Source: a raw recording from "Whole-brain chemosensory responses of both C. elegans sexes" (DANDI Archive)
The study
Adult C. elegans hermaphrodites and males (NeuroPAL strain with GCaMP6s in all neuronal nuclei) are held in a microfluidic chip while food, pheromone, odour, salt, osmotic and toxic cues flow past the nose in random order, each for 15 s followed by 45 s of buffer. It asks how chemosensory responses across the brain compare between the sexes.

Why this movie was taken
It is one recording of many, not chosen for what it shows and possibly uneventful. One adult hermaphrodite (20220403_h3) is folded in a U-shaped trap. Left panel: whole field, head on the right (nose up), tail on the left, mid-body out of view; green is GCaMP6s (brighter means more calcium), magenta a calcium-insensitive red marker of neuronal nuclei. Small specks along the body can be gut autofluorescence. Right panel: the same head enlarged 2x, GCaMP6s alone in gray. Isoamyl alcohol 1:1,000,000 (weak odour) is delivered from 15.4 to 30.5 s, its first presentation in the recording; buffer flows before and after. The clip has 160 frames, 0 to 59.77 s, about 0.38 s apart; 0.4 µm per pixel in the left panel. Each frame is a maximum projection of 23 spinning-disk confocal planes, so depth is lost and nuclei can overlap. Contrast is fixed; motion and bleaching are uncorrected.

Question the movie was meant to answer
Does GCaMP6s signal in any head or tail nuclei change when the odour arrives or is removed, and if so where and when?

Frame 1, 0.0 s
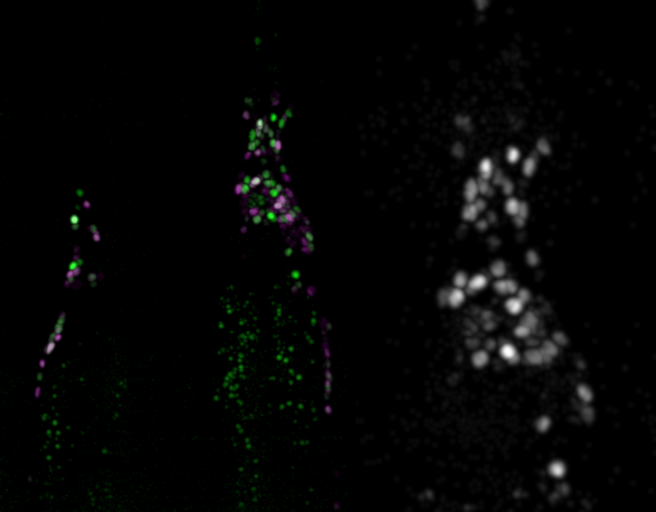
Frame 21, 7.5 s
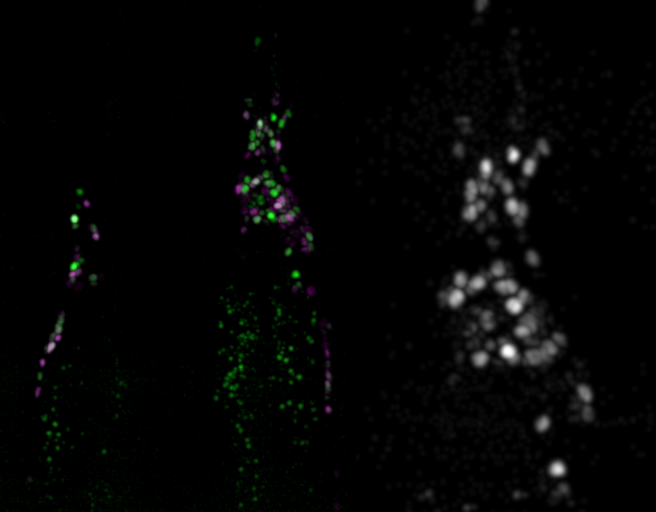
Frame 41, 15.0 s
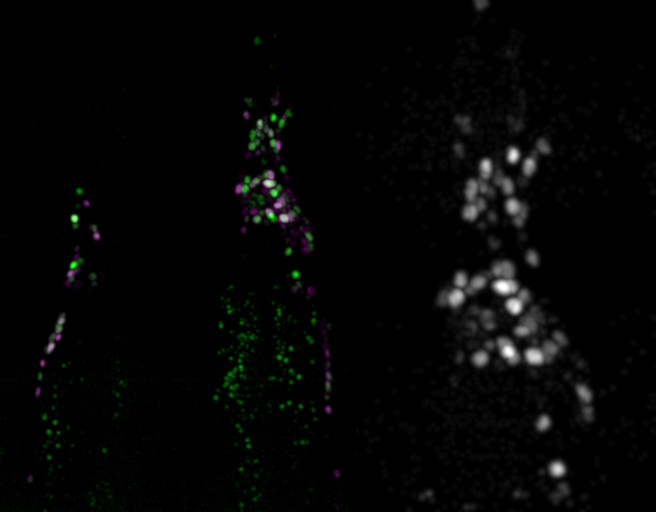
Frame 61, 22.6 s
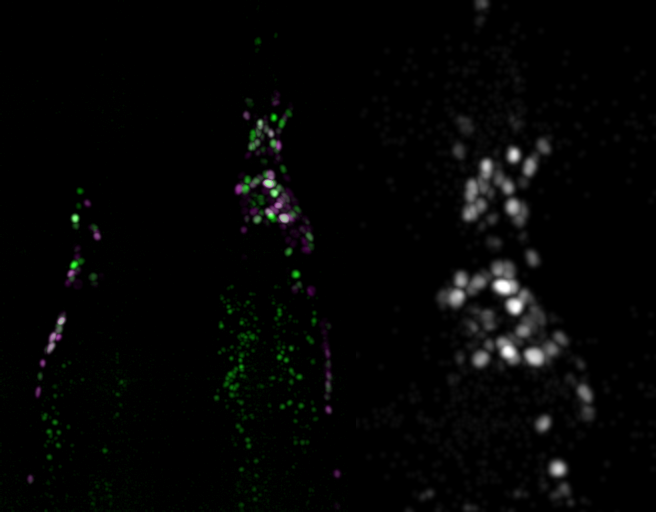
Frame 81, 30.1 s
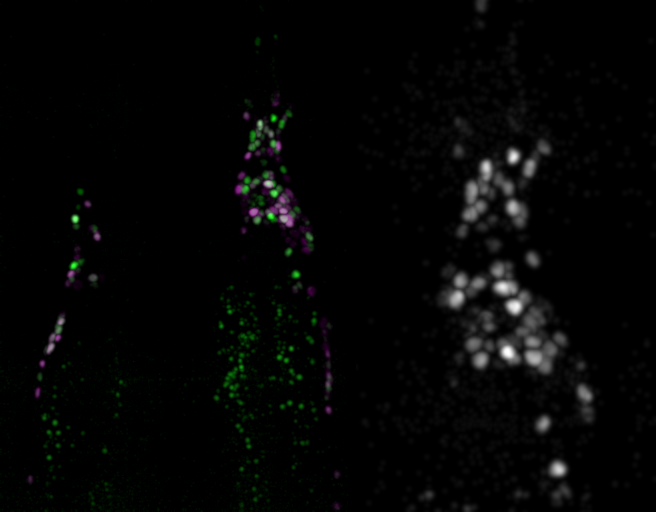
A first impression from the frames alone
The marker labelled calcium-insensitive carries the larger activity signal, so the channel labels may be exchanged. The notes' measurements show this marker changing up to about sixfold in single nuclei whose GCaMP6s changes far less. In many nuclei the GCaMP6s change is about 7% of the marker change, as fixed spectral bleed-through would give. Neighbouring nuclei change in opposite directions without moving, so focus shift or bleaching is a poor explanation. A structural red marker should not do this. Exchanged labels are an inference. If correct, the nominal GCaMP6s panel under-reports activity, and a weak odour response would be sought in the wrong channel.

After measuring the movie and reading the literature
Colour labels in these worm brain movies look swapped
In all six worm recordings I measured, the colour described as a steady marker changes strongly in single nerve-cell nuclei while the colour described as the calcium signal mostly shows a faint (about 5%) copy, so the two labels have probably been exchanged, although the raw file that would settle it could not be opened.

A calcium indicator should brighten as a neuron becomes active; a structural marker in the same nucleus should not. Here the roles look reversed, but the decisive check, channel order in the raw file, could not be made: the record leaves indicator and filters blank and the paper is not open.

Seen. One posterior-ganglion nucleus brightens 6-fold in the 'calcium-insensitive' magenta and decays again, with nominal GCaMP6s changing 1.37-fold; the solitary nucleus behind the head rises 4-fold with green nearly flat. Change and static green coincide within 1 px. Isolated nuclei stay sharp and in place, and 15 of 56 neighbouring pairs are strongly opposite. Green follows magenta at a slope of about 0.05 on a nucleus-specific offset, in six of six animals (0.045-0.068 in nuclei with r>0.8).

Direction. If green were GCaMP leaking into magenta at that slope, magenta would be about 20 times green wherever green is bright. In 130 of 137 magenta-active spots resting magenta was under 10 times green.

Against. A symmetric test is less clean than I first thought. Of 361 visible unclipped spots, magenta changed >1.5-fold in 144, with green quiet in 27; green changed in 102, with magenta quiet in 11; in the main movie quiet partners were 2 and 2. Less smoothing gives 24 of 151 green changes with quiet magenta; 11 of these track their own magenta at r>=0.75, most others are near noise, a few are unexplained. Of 59 large green changes, 5 lack a magenta change. Fixed-fraction unmixing did not flatten green in this movie. Green is nearly dark in some cord nuclei, unlike a panneuronal marker.

Projection. Maximum projection hides depth. It could explain 9 of 19 apparent magenta-only nuclei, where change and static green are 1.7-4.1 px apart, including one I withdraw. It cannot create multi-fold change in isolated, stationary nuclei. Display clipping hides magenta peaks.

Inferred. Magenta is the main calcium channel (about 92%); exchanged labels are the simplest cause (about 85%), origin unknown. Two channels both carrying GCaMP remains possible. The claim covers the six clips measured, and nothing implies the authors used the wrong channel. The nearest paper opened, PMC8367385, shows that blue excitation with orange emission reads CyOFP, a possible source of patchy green; untested.

Consequence. The gray head panel probably shows mostly reference signal, so odour responses should be sought in magenta. There, steps at odour onset were no more frequent than at other times (6 against 0-14). This is a labelling correction, not new biology.

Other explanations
Both channels carry GCaMP, or a filter or laser arrangement other than a simple swap: about 7%; magenta would still be the main activity channel, and it fits the dim green in some cord nuclei.
Labels correct, green leaking into magenta: about 3%. Needs a 20-fold leak; contradicted in 130 of 137 spots, subject to overlap.
Motion, focus or overlap as the whole cause: about 2%. Isolated nuclei stay sharp and in place. Overlap is real: among 19 apparent magenta-only nuclei, 9 have a change centre 1.7-4.1 px from the static green; 10 lie within 1.5 px.
Bleaching or photoswitching of a real red marker: about 1%. Changes go both ways and differ between neighbours.
Photoconverted calcium-sensitive red GCaMP (PMC4575167): about 1%. Reported with reduced sensitivity.
Display or codec leak: about 1%. R=B everywhere and magenta-only changes exist.

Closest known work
Nearest: PMC8367385 (opened). Same: NeuroPAL with GCaMP6s, red channel used as reference; lists 488 nm excitation with 589-625 nm emission for CyOFP and 561 nm for TagRFP-T. Differs: no label exchange. Left as new: only the labelling problem in these six clips.
PMC10959381 (opened): an RFP channel is typically constant apart from bleaching and movement; magenta here is not.
PMC4575167 (opened): red calcium-responsive GCaMP, with reduced sensitivity.
PMC11228852 (opened): GCaMP6s in NeuroPAL, segmentation on tagRFP-T; no exchange.
PMC7081613 (opened): long-Stokes proteins leaked into neighbouring channels; not calcium.
PMC10494711 (NeuroPAL, tried): not open.
No report of this exchange found.

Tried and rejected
Stimulus locking: magenta steps >20% at odour onset in 6 nuclei, 0-14 at other times in main; food and sorbitol show no clear excess either. One-k unmixing: unstable in dim nuclei and CV not reduced in main. Fold-change ranking: sensitive to background and smoothing, and biased when selected on magenta. The claim that the reverse case never occurs is dropped: it held only for nuclei bright in both channels (1 of 260, clipped) with thresholds that were not symmetric. Peak-following traces jumped between neighbours. Gut specks do not identify the channel (green 1.65, magenta 0.99 raw in main).

